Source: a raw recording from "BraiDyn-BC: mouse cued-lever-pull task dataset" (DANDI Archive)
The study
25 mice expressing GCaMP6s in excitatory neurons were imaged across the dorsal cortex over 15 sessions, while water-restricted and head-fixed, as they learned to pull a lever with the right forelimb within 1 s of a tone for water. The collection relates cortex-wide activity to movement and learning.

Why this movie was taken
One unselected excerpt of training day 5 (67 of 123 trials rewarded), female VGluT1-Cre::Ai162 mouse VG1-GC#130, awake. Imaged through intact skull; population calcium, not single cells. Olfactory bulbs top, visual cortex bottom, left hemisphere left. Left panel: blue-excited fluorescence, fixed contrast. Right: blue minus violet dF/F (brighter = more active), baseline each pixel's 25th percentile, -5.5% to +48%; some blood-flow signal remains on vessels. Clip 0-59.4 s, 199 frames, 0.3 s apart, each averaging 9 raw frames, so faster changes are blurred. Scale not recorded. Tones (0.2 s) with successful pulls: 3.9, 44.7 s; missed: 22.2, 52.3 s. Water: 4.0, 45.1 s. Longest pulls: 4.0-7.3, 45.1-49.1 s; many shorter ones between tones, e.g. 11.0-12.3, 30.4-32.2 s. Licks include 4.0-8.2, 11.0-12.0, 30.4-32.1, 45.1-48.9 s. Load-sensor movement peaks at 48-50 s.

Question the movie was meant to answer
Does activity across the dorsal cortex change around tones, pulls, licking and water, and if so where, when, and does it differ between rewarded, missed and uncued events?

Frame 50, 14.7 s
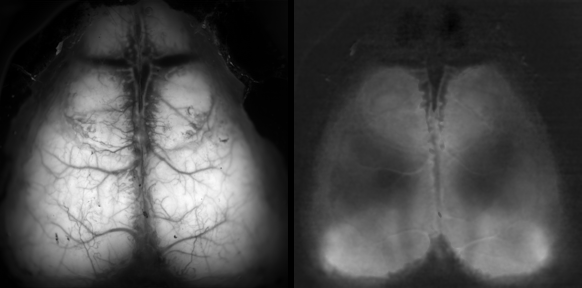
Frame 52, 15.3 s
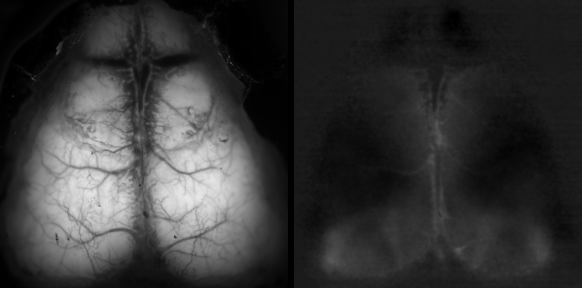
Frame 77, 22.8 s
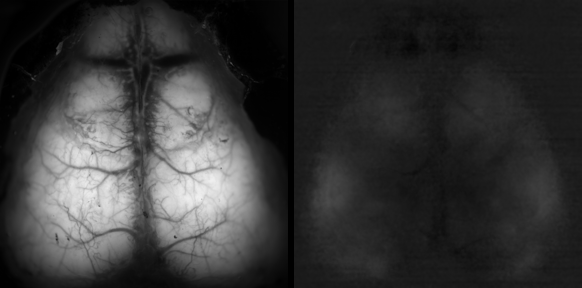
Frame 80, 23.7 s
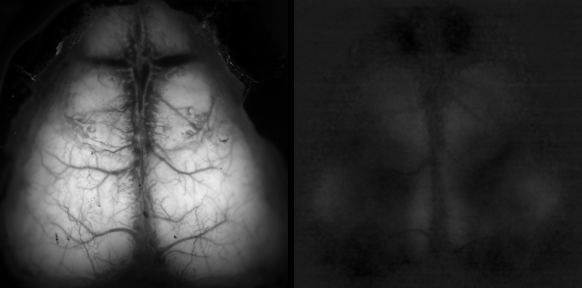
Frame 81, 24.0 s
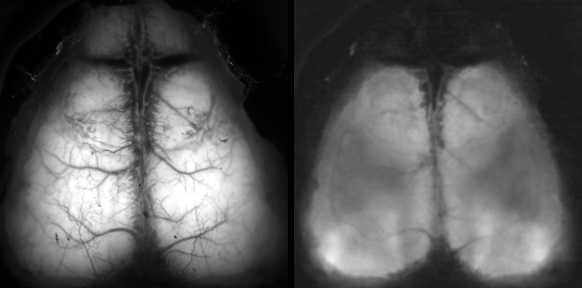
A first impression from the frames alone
A recurring posterior burst motif distinct from the movement network. Frames show abrupt bursts at 14.7 and 24.0 s with nearly the same map: brightest posterolateral visual edges, retrosplenial and frontal participation, weak somatosensory-parietal bands and low bulbs. The notes report a third at 39.9 s without lateral frontal cortex. Each collapses within about 0.6 s and none coincides with a recorded tone, water, pull or lick. The movement bouts recruit a largely complementary map. Inference: a repeatable circuit event, either a spontaneous visual-retrosplenial volley or an aberrant discharge. The visual emphasis differs from the antero-lateral pattern of reported interictal-like events, so it may be a separate class.

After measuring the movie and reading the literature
Three brief visual-cortex bursts in an awake mouse
Three times in one minute, visual and midline cortex of one awake mouse lit up on both sides within a third of a second and largely faded within about 0.6 s, at moments with no recorded tone, water, lick or pull; the cause is not known, and similar bursts in one other mouse often ran into movement.

What cannot be decided comes first: without field potentials, eye video or raw 30 Hz traces, this movie cannot separate an abnormal discharge from a normal network volley.

What is seen is clear. In this awake mouse the back of the cortex ignites at 14.7, 24.0 and 39.9 s. In 3 of 3 events both visual cortices, the retrosplenial strip and medial frontal cortex brighten within one 0.3 s frame, by 24-33 dF/F points in visual cortex, 10-13 times the usual frame-to-frame spread; the next largest jump is 3 times. They fall to 12-31% of the first-frame rise 0.6 s later. The maps repeat (r=0.85-0.95), with the brightest point at the same posterolateral edges, and oppose the lick/pull map (r=-0.53 to -0.75). The second event invades most of the cortex; the third almost spares lateral frontal cortex. Visual cortex can reach more than 20 points slowly at other times; abruptness is the distinctive part.

Could processing have made them? The uncorrected blue panel has the same step, with no shift or repeated frame. Averaging nine raw frames blurs the event but cannot create it; the 25th-percentile baseline changes level, not jumps. The violet channel is not shown. One minute of a 30 min session cannot give a rate.

Repetition is limited. A second mouse, resting, gives six onsets with a similar map (r=0.73-0.78), so the task is not needed; but one falls in a lick/pull bout and several run into movement. The same mouse on day 9 has one lopsided event. Its day-2 clip and two other mice have none. The count is 2 of 6 clips, 2 of 4 mice.

The nearest known result is the report of large, brief, bilateral interictal-like events in GCaMP6 lines (PMC5604087). Those are usually antero-lateral, only occasionally visual or retrosplenial. What is left as new is a posterior-dominant map in this line, in a dataset whose paper says its animals lacked such activity. I put the discharge reading at 40%. Antero-lateral bursts in the same mouse do not strengthen it much, because 4 of 4 come 0-0.5 s before a pull (a check and the event list).

A normal quiet-state or arousal volley is nearly as likely (37%): cortex was low before all three main events, and related visual-medial activity occurs in sleep, although awake ripples mostly deactivate retrosplenial cortex in voltage. A blink, saccade or stray light keeps 17%. The lead of 0.8-1.4 s over the next bout is not significant here (p=0.13-0.26) and is marginal and post hoc when pooled.

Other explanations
1) Normal physiological volley of the visual-medial network (quiet state, drowsiness, ripple-, slow-wave- or PGO-like, or an arousal onset), about 37%, nearly equal. For: cortex low just before 3 of 3 main events (13th, 29th, 16th percentile), load sensor 0.3-0.6 of average in those bins; frames with a moderately similar map (r 0.4-0.8) at low amplitude occur in all 6 clips; visual and medial networks are the most active around sleep/urethane ripples and occipital-retrosplenial transients mark REM. Against: amplitude gap; awake ripples mostly bring voltage deactivation in retrosplenial cortex. Quietness did not hold for all resting-mouse events. Test: LFP, pupil.
2) Unrecorded sensory or ocular event (blink, saccade, stray light, sound), about 17%. For: lateral visual peak on both sides; near-regular spacing in the resting mouse. Against: irregular in the main movie; strong medial frontal and once cortex-wide recruitment; absent in three clips from the same set-up. Test: eye video, light log; not available.
3) Preparation for a bout, about 5%. 3 of 3 main events lead a bout by 0.8-1.4 s, but p=0.13-0.26; pooled 7 of 9 within 1.5 s, p=0.03-0.04; 5 of 9 within 1.0 s, p=0.07-0.14. Windows were chosen after looking and the 30.0 s event (bout at 31.2 s) was left out. Not established.
4) Lamp, camera, blood-flow or motion artefact, about 1%: blue-only step, structured map, sub-pixel stability.

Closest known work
Nearest: PMC5604087 (opened): large, brief, bilateral events in GCaMP6 mice, >10% dF/F, about 0.1-0.5 Hz, identified by prominence versus width. Same: size, brevity, symmetry, stereotypy. Differs: mostly Emx1-Cre;Ai93, usually antero-lateral, typically absent from visual cortex, although on occasion seen in visual or retrosplenial cortex, usually lower or infrequent; confirmed by LFP, which is missing here. Ai162 gave no hit; Slc17a7-Cre;Ai95 0/7, Slc17a7-Cre;Camk2a-tTA;Ai93 1/5. Left as new: a posterior-dominant map in VGluT1-Cre::Ai162, 3 of 3 events in one clip, in a dataset stated to be free of such activity.
PMC5550430 (opened): drug-induced interictal events in awake mouse V1, starting as standing waves in homotopic areas; focal and induced.
PMC7096182 (opened): visual and medial networks most active around ripples in sleep or urethane; similar network, different state and averaging.
PMC9876570 (opened): awake ripples bring voltage deactivation, strongest in agranular retrosplenial cortex.
PMC9653484 (opened): occipital-retrosplenial transients with P-waves in REM, Thy1-GCaMP6s; similar map, asleep mice.
PMC9671502 (not opened; abstract only): pre-movement mesoscale activity in a lever task.

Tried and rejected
Subtraction artefact: rejected, the blue panel alone shows the step. Motion, duplicate frames, lamp flicker: rejected. Ordinary tail of visual fluctuations: disfavoured in the main movie by the jump gap, less clearly in the resting mouse. Predicting the next bout: not significant in the main movie, marginal and post hoc when pooled. One universal motif: rejected, 2 of 6 clips. A class separate from interictal-like events: not supported by map alone, since occasional visual/retrosplenial events are in print. Using the frontal bursts as proof of a discharge-prone mouse: withdrawn, since 4 of 4 come just before or at a pull. Spread inside a burst: not resolvable at 0.3 s. Two last literature searches on spontaneous motifs were refused for quota, so that literature is not fully checked.

